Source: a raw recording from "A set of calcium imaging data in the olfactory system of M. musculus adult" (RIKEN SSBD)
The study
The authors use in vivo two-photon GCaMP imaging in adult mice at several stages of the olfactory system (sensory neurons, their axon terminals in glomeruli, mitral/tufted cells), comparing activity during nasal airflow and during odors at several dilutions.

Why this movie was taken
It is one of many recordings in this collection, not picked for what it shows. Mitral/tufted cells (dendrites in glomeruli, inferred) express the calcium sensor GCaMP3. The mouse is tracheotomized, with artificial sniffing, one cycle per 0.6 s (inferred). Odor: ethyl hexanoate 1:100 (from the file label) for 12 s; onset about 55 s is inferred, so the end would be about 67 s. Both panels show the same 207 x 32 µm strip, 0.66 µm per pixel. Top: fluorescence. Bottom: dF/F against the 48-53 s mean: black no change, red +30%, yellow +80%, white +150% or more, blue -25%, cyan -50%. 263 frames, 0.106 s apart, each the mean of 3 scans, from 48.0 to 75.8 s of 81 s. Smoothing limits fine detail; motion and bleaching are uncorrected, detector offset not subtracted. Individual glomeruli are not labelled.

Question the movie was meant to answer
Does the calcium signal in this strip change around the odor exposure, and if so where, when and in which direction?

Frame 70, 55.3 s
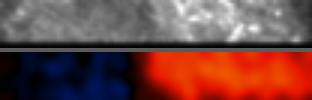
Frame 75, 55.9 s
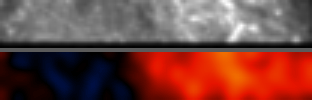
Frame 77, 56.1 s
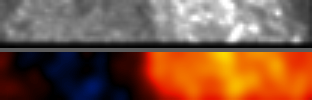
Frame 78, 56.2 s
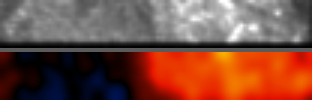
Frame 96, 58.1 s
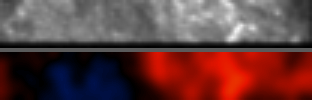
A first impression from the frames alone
Hidden suppression: the airflow ripple nearly disappears although mean calcium hardly changes. From the earlier notes' measurements: the faint 0.6 s ripple falls from about ±2% to about ±0.5% soon after odor arrives, while the mean stays within a few percent of baseline. The sampled frames agree: this side keeps nearly the same weak patchwork at both peaks and troughs of the other side's sniff bursts (55.9-62.4 s). Inference: odor may remove the airflow-driven input to these tufts, a suppression that mean dF/F would miss because little resting calcium is available to lose. The same region later gives the off-response, so the two may share a cause.

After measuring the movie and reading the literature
Odor briefly quiets airflow rhythm beside active glomerulus
In four of four recordings of one spot in the mouse olfactory bulb, the small calcium rhythm caused by each artificial sniff fell to about a third or less for the first few seconds of an odor on the side the odor did not excite, and then partly returned in three of the four.

The tests that would settle this finding were not available: no blank trial, other dilution, sensory-terminal movie or airflow trace. One test that could be run came out against the first reader's stronger idea, and is given below.

Before odor, both sides of this strip of olfactory bulb carry a small calcium rhythm at the artificial-sniff frequency. When ethyl hexanoate arrives the right side bursts with each sniff. On the left the rhythm falls, in four of four trials of this one field, to 26-32% of its size just before odor during the first 3.4 s. It then partly returns in three of the four, and in trial 24 ends above its pre-odor size while odor is still on. The first reader's 'nearly disappears' to frame 178 is therefore too long. In two of the four the rhythm was already declining before odor, although the first odor window is lower than both pre-odor windows in every trial.

Artefacts do not easily explain the drop. The right side keeps pulsing, so airflow continued. Spilled light would have increased the left rhythm. Registering the frames leaves the values unchanged, and the dF/F panel gives the same drop. A rhythm of the pre-odor size added to the odor window is recovered. Averaging three scans and smoothing act equally throughout. Out-of-plane drift is untested, and the left signal does correlate with sideways motion after odor.

The suppression is not fully hidden. The mean dips 1-10% at x 40-120 in all four trials, but at x 0-40 it rises slightly in two; later the whole side climbs 4-12% above baseline before odor ends. Slower fluctuations also shrink early, so this is a brief quieting of ongoing activity, not only of the airflow rhythm.

Places losing most rhythm do give larger off responses (rho 0.66), but that falls to 0.13 once pre-odor rhythm size is controlled. A shared cause is not shown.

Brief odor suppression of ongoing activity is the best reading. Inhibition from the neighbor and reduced sensory input remain equally open, and a small tonic excitation is not excluded.

The ingredients are known. The nearest paper opened, PMC8059884, shows sniff coupling of glutamate input falling with concentration for esters, and suppression following reduced input. Excited and suppressed mitral/tufted glomeruli together are in PMC11908152, responses without mean-rate change in PMC3260228, and the limits of GCaMP for suppression in PMC6597857. The probable source paper could not be read. What is left is a modest new case: loss of the air rhythm at odor onset in one field.

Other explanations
1. Lateral inhibition from the excited right region: about 38%. For: adjacent, sudden at odor onset, mean dip larger at x 40-120 than at x 0-40. Against: no direct test.
2. Odorant lowering sensory input to the left glomerulus: about 37%. For: suppressive mitral/tufted calcium responses nearly always go with reduced glutamate (PMC8059884). Against: no terminal movie of this field.
3. Weak tonic excitation or retiming that flattens the ripple without suppression: about 15%. For: the mean rises at x 0-40 in 2 of 4 and everywhere late. Against: the mean dips at x 40-120 in 4 of 4 and slow fluctuations fall.
4. Spontaneous waxing and waning of the ripple: about 5%. For: decline before odor in 2 of 4. Against: the first odor window is lower than either pre-odor window in 4 of 4.
5. Motion, pulsation or focal shift: about 3%. Registration leaves the result unchanged; sniff-frequency dx is at most 0.08 px before odor. Against this dismissal: the left signal correlates with dx at 0.28-0.60 after odor and dx drifts about 1 px during odor; out-of-plane drift is untested.
6. Spillover from the right: about 2%. It would grow during odor; the left/right ripple ratio falls from 0.34-0.53 to 0.02-0.08. It may supply the remnant in trials 25 and 23.
7. Processing: each frame is the mean of 3 scans (9.4 frames/s, about 5.7 per sniff) and the panels are smoothed. This attenuates a ripple equally before, during and after odor, so it could not by itself produce the change; the excerpt leaves only 7 s before odor, limiting the baseline. The fixed gray contrast and the separate dF/F panel agree. Below 1%.

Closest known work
Nearest opened: PMC8059884, imaging of glutamate onto mitral/tufted dendrites with paired calcium. Same: sniff coherence of the glutamate signal drops as concentration rises, in the tested esters (ethyl hexanoate is also an ester), and suppressive calcium responses usually accompany reduced glutamate. Differs: glomerulus-odor pairs during odor, not loss of a pre-odor air ripple next to an excited glomerulus. What is left as new: only that the air ripple itself drops at odor onset with a small mean change, in one field.
PMC6597857 (opened): inhalation-linked suppression including to clean air; detecting it by GCaMP depends on baseline activity.
PMC3260228 (opened): mitral/tufted responses without mean-rate change; spikes in awake mice, retiming rather than silencing.
PMC11908152 (opened): excited and suppressed mitral/tufted glomeruli in the same preparation, explained by interglomerular inhibition; passages only.
PMC7378796 (opened): sniff-locking at baseline and odor-inhibited cells; not this measure.
PMC7335155 (opened): antagonism in sensory neurons, supports receptor-level inhibition only in principle.
PMC3610170 (opened): sniff-driven glomerular signals, also in clean air.

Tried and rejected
Rejected as main causes: in-plane motion, spillover, stopped airflow, saturation, duplicate frames, an insensitive measurement. Rejected as a claim: ripple loss independently predicting off-response size, and a near-disappearance lasting the whole odor. The block analysis in a check failed and was rerun in a check. Trial-to-trial prediction was not attempted with four trials. Ten searches were used; a check was refused.

